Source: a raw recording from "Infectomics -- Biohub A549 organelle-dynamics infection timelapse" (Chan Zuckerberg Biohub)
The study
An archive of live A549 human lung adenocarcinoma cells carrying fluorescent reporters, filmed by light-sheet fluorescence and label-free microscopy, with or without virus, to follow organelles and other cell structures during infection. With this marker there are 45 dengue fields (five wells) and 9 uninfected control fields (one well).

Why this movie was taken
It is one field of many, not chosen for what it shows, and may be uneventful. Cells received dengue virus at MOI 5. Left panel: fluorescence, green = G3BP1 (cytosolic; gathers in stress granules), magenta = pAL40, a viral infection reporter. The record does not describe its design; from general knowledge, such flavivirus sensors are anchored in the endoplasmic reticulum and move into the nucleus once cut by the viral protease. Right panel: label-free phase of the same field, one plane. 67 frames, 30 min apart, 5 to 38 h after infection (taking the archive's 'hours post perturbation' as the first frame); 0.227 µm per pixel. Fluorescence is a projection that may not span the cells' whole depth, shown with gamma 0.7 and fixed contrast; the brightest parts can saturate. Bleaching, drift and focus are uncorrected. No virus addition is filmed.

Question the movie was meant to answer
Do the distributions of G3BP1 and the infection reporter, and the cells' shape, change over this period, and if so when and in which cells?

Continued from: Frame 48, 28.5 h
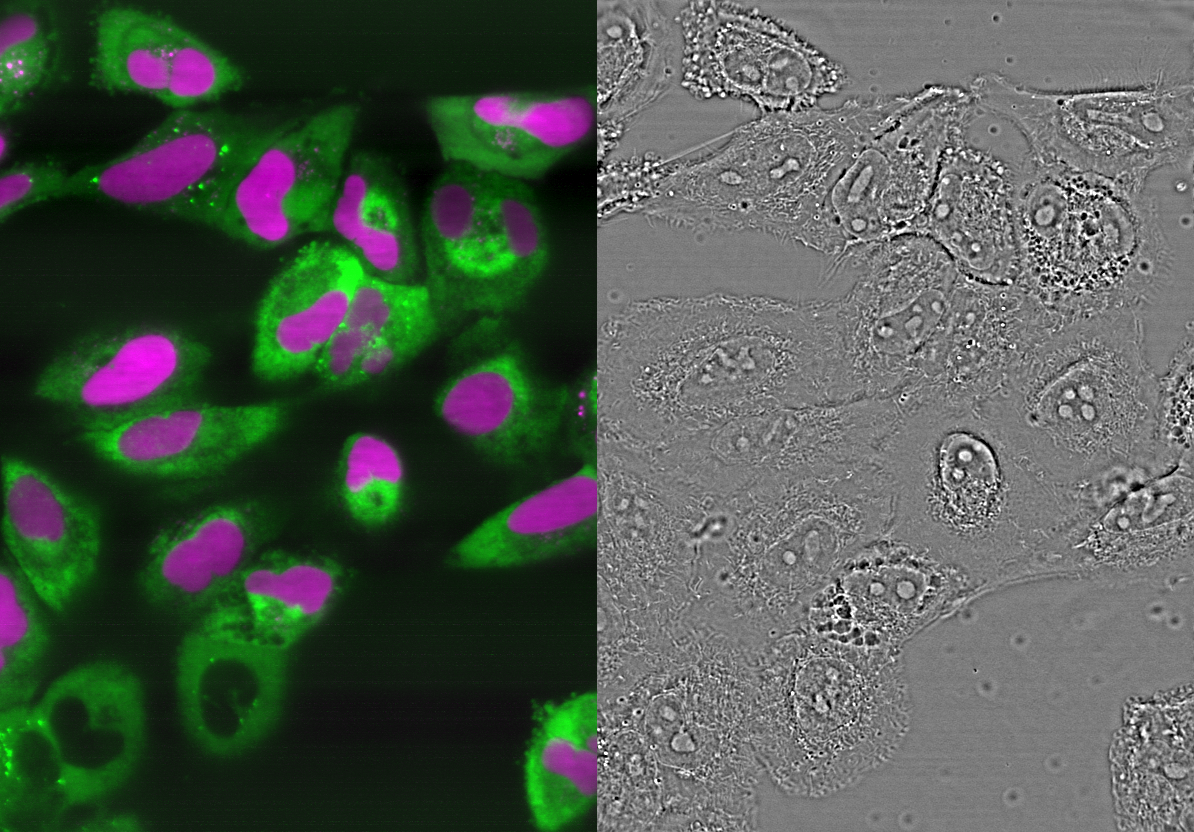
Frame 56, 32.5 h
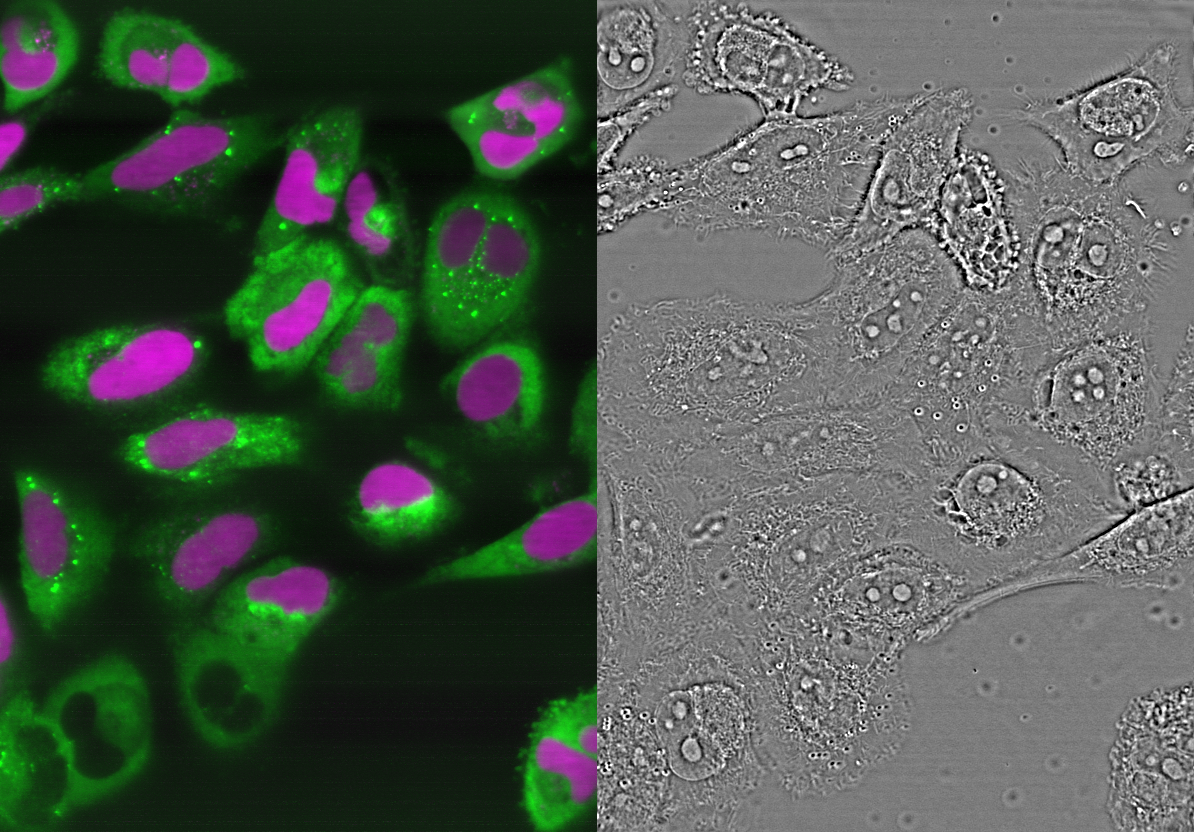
G3BP1 condensation spreads to more cells, most clearly in the large upper-right cell. Through 31.0 h its cytosol is vacuolated and G3BP1 is concentrated beside the two nuclei, the patch already fading. Within the next half hour the patch disperses and small foci appear, and by 32.0-32.5 h larger discrete foci dot the flat cytoplasm. Stress granules following translation arrest are likely; the exchange also shows that perinuclear enrichment can be reversible and need not mark a stable viral factory. Foci appear by about 30.5 h in the narrow-nucleus cell's left neighbour, a left-side elongated cell and the top-right cell, then at the left edge, so onset remains cell by cell. The broad cell's right daughter keeps foci to about 30 h and then smooths again, and the right-hand puncta-poor cell keeps specks around its reporter-dark nucleus.

Vacuolation also passes in waves: the round cell on the right fills and clears between 30.5 and 32.5 h. One puncta-poor cell does so near 29-30 h while still pAL40-dark, so vacuoles are not specific to reporter-positive cells.

The upper inner-margin daughter, itself heavily vacuolated at 29-31.5 h, spreads as its G3BP1 ring becomes a nuclear cap. The narrow-nucleus cell shrinks, stays vacuolated and loses cytosolic G3BP1 and some nuclear pAL40, possibly through early death.

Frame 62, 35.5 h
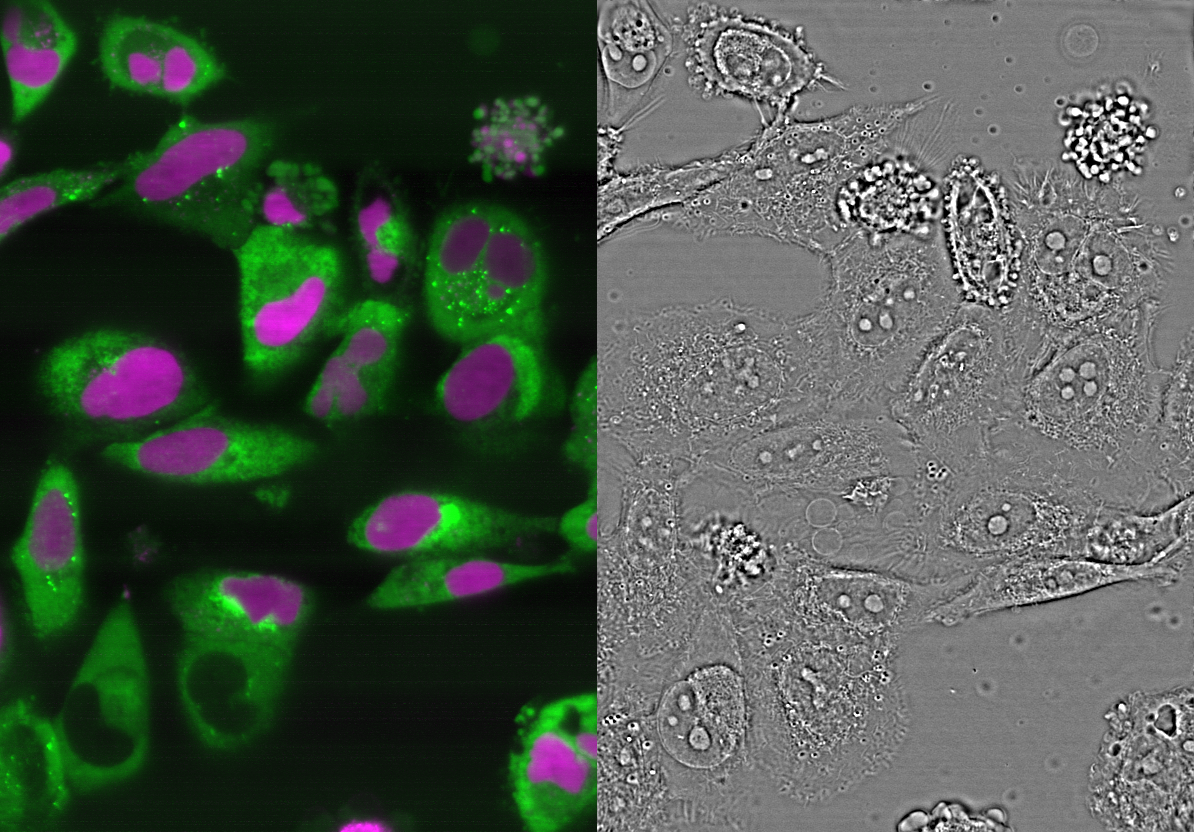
Cell death now becomes a recurrent outcome. The foci-bearing top-right cell collapses between 33.0 and 33.5 h and is a cluster of blebs by 34.0 h. A flat, reporter-positive cell above the puncta-poor pair shrinks onto retraction fibres at 34.0 h, pAL40 spilling into its cytoplasm, then fragments and loses most fluorescence by 35.5 h. The narrow-nucleus cell's left neighbour, still attached at 35.0 h, is blebbed with a compact nucleus by 35.5 h. Apoptosis with nuclear-barrier failure fits best. In uninfected control fields of the same experiment the cells keep spreading through these hours, with only isolated blebbed bodies, so infection is the likely cause of the cluster of deaths, though not shown for any one cell. G3BP1 foci do not set fate: the large upper-right cell keeps its foci and lives, while the elongated central cell dissolves its foci by about 34.5 h.

The narrow-nucleus cell stays shrunken but intact, weakening my early-death reading. At the right edge, pAL40 disperses in a cell at 33.5-34.0 h and is nuclear again by 34.5 h, so division probably continues. The upper inner-margin daughter's G3BP1 cap condenses into a juxtanuclear body as the cell elongates. The puncta-poor pair stays dark and alive.

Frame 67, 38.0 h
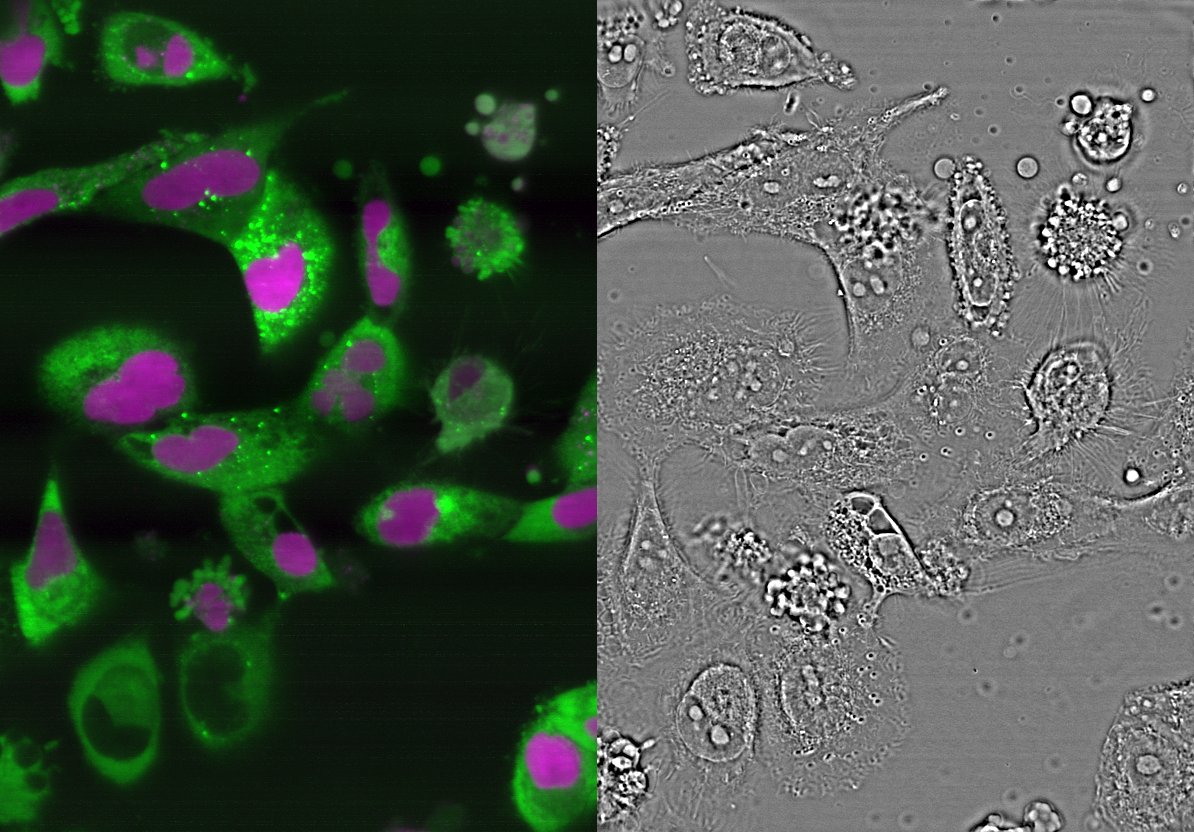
Cell death accelerates as stress-granule formation continues. The large upper-right cell keeps its G3BP1 foci to 37.0 h, contracts at 37.5 h and is a blebbed sphere with little nuclear pAL40 by 38.0 h, so its survival with foci was only temporary. Its lower neighbour rounds onto retraction fibres by 37.5 h as pAL40 appears in its cytoplasm, consistent with nuclear-barrier failure. The cell above the puncta-poor pair, rich in perinuclear G3BP1, is intact at 37.5 h and blebbed by 38.0 h. The reporter-dark cell at the lower-left edge, which had carried G3BP1 foci for many hours, also blebs by 37.0 h, so neither foci nor death requires detectable pAL40; this cell was probably infected but lacked the sensor.

The reporter-bright cell beside the inner gap holds G3BP1 diffuse until 37.0 h, then fills with foci by 37.5 h, probably after abrupt translation arrest; sparser foci appear in the flat cell below. A migrating spindle-shaped cell develops large vacuoles.

The puncta-poor pair remains dark and attached, the right-hand cell still with specks around its nucleus. Nuclear reporter rise thus preceded widespread foci and deaths. Uninfected control fields develop neither the nuclear signal nor this wave of foci and death by 38 h, which ties the sequence to the infected wells without proving which step causes the next.

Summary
These A549 cells hold G3BP1 in the cytosol, where it can condense with stalled mRNAs, and carry pAL40, probably an ER-anchored sensor freed by viral protease. At 5 h, G3BP1 was diffuse and pAL40 lay mostly in perinuclear puncta. From about 9-11 h, pAL40 built up in nuclei cell by cell and was strong in most by 19 h; puncta nearly vanished by 25.5 h, whereas they thinned but persisted in uninfected cells, as if the reporter pool had moved. Positive cells still divided (11.5-12, 13.5-15 and 19-19.5 h): pAL40 dispersed in mitosis and soon returned to rebuilt nuclei.

Foci resembling stress granules first appeared in one isolated cell at 14 h, dissolved within about 2 h, and that cell died at 18 h. Others followed from 17.5-19.5 h and more widely from 24 h, some dissolving and returning. From about 21-22.5 h, G3BP1 also gathered in pockets against indented nuclei. Vacuoles came and went from 26 h. Blebbing deaths, isolated before, became frequent from 33 h. Protease activity, then translation arrest and death, is a plausible sequence, but not a proven causal one.

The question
Largely answered: all three change. Nuclear pAL40 rises in most reporter-expressing cells between 9 and 19 h (compare 5, 12 and 19 h), with late responders. A second dengue well shows the same course, while two uninfected fields, both from the one control well, show no nuclear rise, no late increase in bright G3BP1 foci, no evident vacuolation and only isolated deaths, so the changes go with infection. The puncta-poor pair stays at background pAL40 throughout, probably for lack of reporter: one of the pair gains foci and the other vacuoles, and a third reporter-dark cell forms foci and dies, so dark cells are not an uninfected control. G3BP1 gains perinuclear pockets from about 22 h (25.5 h frame) and dispersed foci in a subset: the isolated right-hand cell at 14-15.5 h, the broad cell's right daughter at 24-25 h, the large upper-right cell from 31.5 h and the cell beside the inner gap by 37.5 h. Rounding before 20 h is mostly mitosis; from 33 h, blebbing death dominates (38 h). Viral staining is still needed to say which cells are infected.

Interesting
1. G3BP1 pockets bend nuclei, sometimes as rings around a cytosol-excluding centre (22.5-28.5 h). They could be replication compartments, crowded organelles or thick cytoplasm. The enrichment is clear, but its viral identity is uncertain, since one patch dispersed by 31.5 h. Staining for dsRNA, NS3, Golgi and LAMP1, plus correlative electron microscopy, would distinguish these.

2. Granule-like foci come and go: the isolated cell's lasted about 1.5-2 h, and one daughter of the broad cell formed them at 24-25 h, lost most by 25.5 h, carried a few at 26.5-27.5 h and many again at 28.5 h, while its sister was diffuse at 25 h. Translation may stall and restart cell by cell, as described for hepatitis C virus in interferon-treated cells (PMC4996823). I am fairly confident of cycling. Faster imaging with a second granule marker, puromycin labelling, cycloheximide and PKR knockout would test it.

3. Large vacuoles fill and clear within hours, including in one pAL40-dark cell. They may be macropinosomes, swollen endolysosomes or dilated ER. Reversibility is clear and they are not evident in the uninfected fields, but their origin is not known. Dextran uptake, LAMP1 and ER-lumen markers would tell.

